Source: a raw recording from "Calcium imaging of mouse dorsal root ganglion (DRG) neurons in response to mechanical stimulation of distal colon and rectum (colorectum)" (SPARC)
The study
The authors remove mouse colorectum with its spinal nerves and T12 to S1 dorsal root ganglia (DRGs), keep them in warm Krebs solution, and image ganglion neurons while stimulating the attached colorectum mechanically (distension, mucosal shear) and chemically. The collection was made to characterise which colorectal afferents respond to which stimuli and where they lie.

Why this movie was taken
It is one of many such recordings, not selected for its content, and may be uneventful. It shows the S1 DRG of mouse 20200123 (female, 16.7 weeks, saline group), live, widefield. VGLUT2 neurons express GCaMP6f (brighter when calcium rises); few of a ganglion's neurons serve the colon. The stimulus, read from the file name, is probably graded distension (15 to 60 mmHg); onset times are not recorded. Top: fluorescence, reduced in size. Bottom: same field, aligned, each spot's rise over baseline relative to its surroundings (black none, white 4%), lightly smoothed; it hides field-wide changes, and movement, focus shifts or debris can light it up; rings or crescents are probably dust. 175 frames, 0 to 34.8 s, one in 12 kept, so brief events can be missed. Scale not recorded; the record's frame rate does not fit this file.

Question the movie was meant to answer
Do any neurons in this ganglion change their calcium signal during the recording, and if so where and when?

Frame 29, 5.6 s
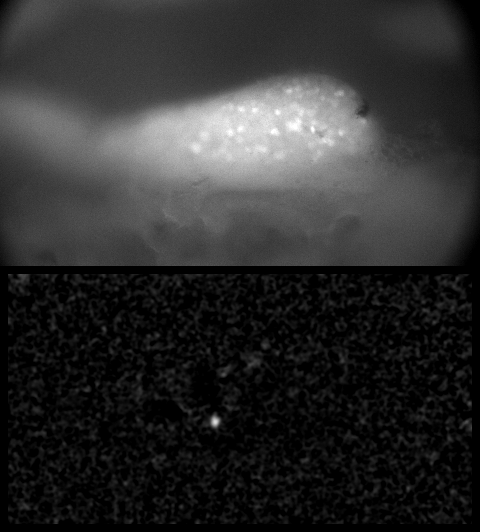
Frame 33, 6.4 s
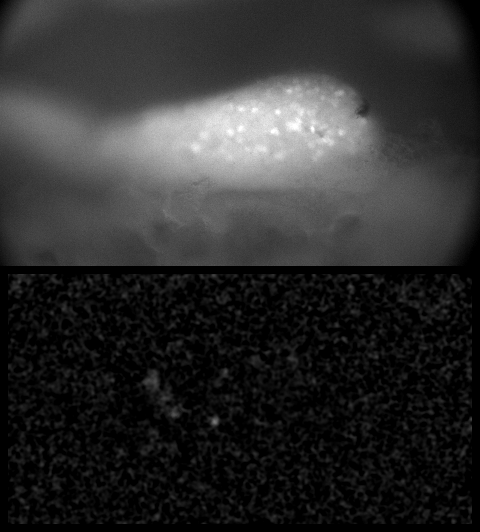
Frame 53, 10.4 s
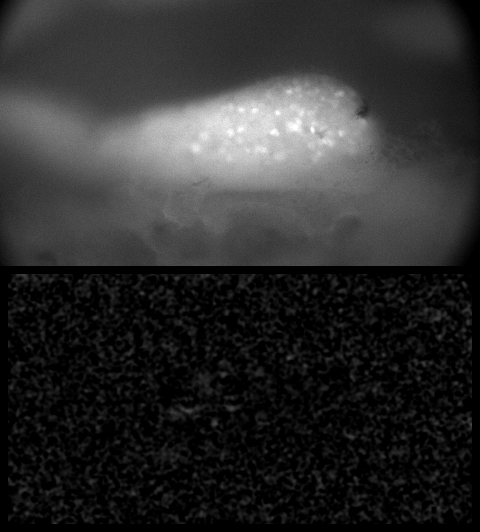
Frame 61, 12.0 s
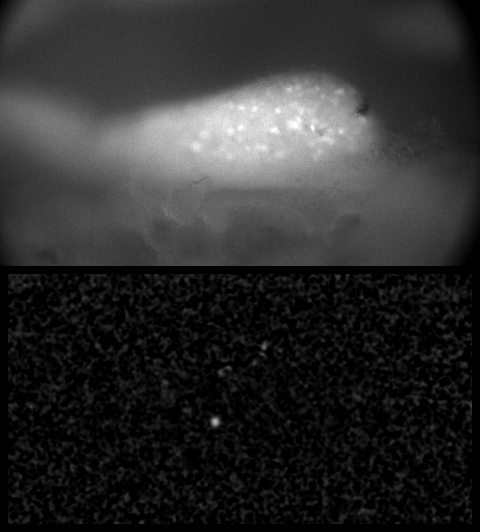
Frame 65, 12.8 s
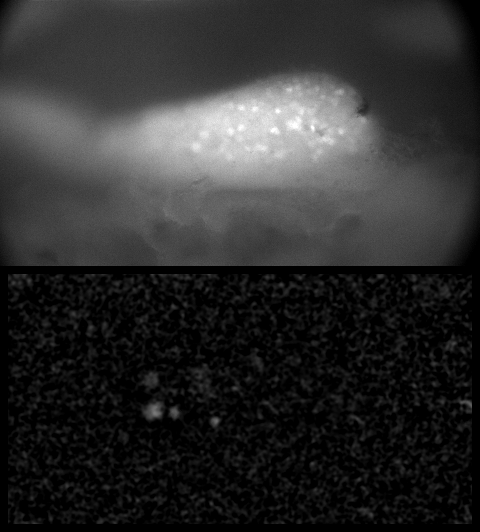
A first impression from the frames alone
Each step onset is followed by the spontaneously active neuron's longest silences, so it may not be independent of stretch. My notes called this neuron independent because its rises begin before the jumps. The pauses suggest otherwise. Its last rise near each step and the next clear one are about 5.8 to 9.2 s, 12.2 to 15.2 s, 18.4 to 21.0 s and 25.0 to 31.0 s, gaps of about 3.4, 3.0, 2.6 and 6 s. Elsewhere the gaps are mostly 0.6 to 1.8 s. The four longest gaps therefore all follow step onsets, and the longest follows the last step. Defocus by displacement is unlikely to explain this, because the same soma gives clear rises near 9.2, 15.2, 16.4, 21.0 and 22.6 s while the ganglion is still displaced. Possible causes (inference) are afterhyperpolarisation following onset spikes hidden in an ongoing rise, an ending in pelvic tissue that is unloaded when the gut fills, interaction between somata or through satellite glia, or chance alignment of a slow intrinsic rhythm with the 6.4 s cycle. Stretch that silences an afferent would be an unusual response class and would be missed by scoring only increases. The pattern was found after the fact, in four trials of one cell.

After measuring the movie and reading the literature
Neuron's pauses after gut stretching mostly fail to repeat
In one recording a self-active sensory neuron went quiet for about 3 to 6 seconds around each of four gut-stretching steps, but in two further recordings only 2 of 6 testable steps looked like that and long pauses also came without steps, so chance is the likeliest explanation though a weak effect of stretch is not excluded.

The decisive tests come first: full-rate event detection and randomised step intervals could not be run, and the main repeat test came out against a pause after every step. Cause and mechanism are untested.

A few neurons in this S1 ganglion brighten when the attached colon is inflated. One small soma on the lower flank instead gives brief calcium rises about every 1.2 s without an obvious trigger. In this movie its quiet spells line up with inflation (seen): the four longest of 19 gaps, 4.0, 3.4, 2.6 and 6.0 s, each start within about 0.2 s of a step, two at or just before it. No event falls 0.3-2.3 s after any onset, where 4.6 are expected (p about 0.03). The test was chosen after the pattern was seen; other choices give 0.07-0.16.

Could processing have produced it? I re-registered the fluorescence panel, and its trace agrees with the processed one (r=0.96). Artificial 2% transients placed in the silences were recovered 42 of 47 times, so displacement does not hide ordinary events. But 1% transients were found only 8 of 47 times, and one frame in 12 was kept, so small events may be missing.

The repeats narrow the claim. A soma at the same position fires in all five S1 movies analysed; that it is one cell is inferred. In the second distension movie it fires straight through steps two and three, and only step four starts a long gap. A third movie, labelled shear, has distension-like timing in its responding cells, so I infer distension. There the soma fires through step one, is already silent around steps two and three, and goes quiet after step four. Thus 2 of 6 testable steps repeat, and 7 completed long gaps in the other movies do not start at an onset.

Some measurements favour a real link. Counting 0.7-2.7 s after onset, the two repeats alone have 4 events against 7.5 expected (p=0.026), and all twelve steps have 5 against 12.1 (p=0.007). With other windows the pooled value rises to 0.12 and the repeats-only value to 0.76. Late windows are also lowered by an event near onset followed by an ordinary interval, and by the silence that began before step two.

I therefore favour chance alignment of an irregular rhythm with a regular step cycle (55%). A weak, state-dependent pause (22%) or an onset event that retimes the rhythm (16%) remains open.

The nearest paper opened, PMC7991386, classifies afferents by evoked rises, and the passages read contain no pausing cell. A stretch-paused neuron would be new, but one cell in one mouse does not establish it.

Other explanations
(1) Weak or state-dependent pause caused by stretch (about 22%). For: main movie 4/4; step 4 of lyr1_2 and of lyr2_2-S; late-window tests. Against: steps 2-3 of lyr1_2, step 1 of lyr2_2-S. 
(2) Stretch evokes or retimes an event at onset, followed by a usual interval, adaptation or afterhyperpolarisation (about 16%). For: an event near onset at 4/4 main and 3/4 lyr1_2 steps; would explain why only late windows are significant in the repeats. Against: coincidences expected by chance are 2.1 and 2.5 of 4 (p=0.18, 0.51); gap length does not follow preceding calcium level (pooled rho 0.08, p=0.43). 
(3) Displacement, focus or sampling hiding events (about 4%). Against: 2% injections recovered 42/47, similar amplitudes on and off plateaus, events visible at similar displacement in lyr1_2. Not excluded for transients near 1%. 
(4) Interaction with neighbouring cells (about 3%). No lagged coupling with five nearby sites (largest |r| 0.23); slow inhibition untested.

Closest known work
PMC7991386 (opened, passages): nearest; same laboratory, preparation and step protocol. It scores evoked rises, not pauses. PMC6513768 (opened, passages): 2019 predecessor, 791 colorectal afferents, the same four classes, transients resolve single spikes to 4 Hz; the passages returned contain no pausing cell. PMC3791392 (opened, passages): maintained stretch of mouse colon gives ongoing calcium transients in spinal afferent endings, the opposite sign. PMC12140901 (opened, passages): sporadic spontaneous DRG firing, but clustered, after nerve injury and vascular. PMC10972749 (abstract only, not opened): vagal neurons detect airway compression but not stretch; another organ. What would be left as new is a gut-stretch-linked pause in an ongoing-active DRG neuron, and that is not established here.

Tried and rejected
Displacement hiding 2% events: rejected. Lower rate over whole plateaus: not significant (p=0.19 main, 0.34 lyr1_2). Onset-locked or offset-locked events: not above chance. Pause length set by preceding calcium: no relation. Neighbour coupling: none seen. Flow onset pausing the cell: the lyr1_3-S gap (2.2-5.4 s at 1.2% threshold, 3.4-5.4 at 0.9%) starts before flow onset near 4.0-4.2 s, and in lyr0_3-S the cell fires at 5.0 and 6.4 s. Dating lyr2_2-S steps by dust or field motion was too noisy, so they rest on a neighbouring cell (threshold crossings 4.8, 11.2, 17.6, 24.2 s). The random-spacing test ending a check is not relied on: it gives 0 for three movies (which favours the finding) but 1.0 for the nearly silent lyr2_2-S. 'Not real' refers to the link with stretch; the pauses themselves are real.

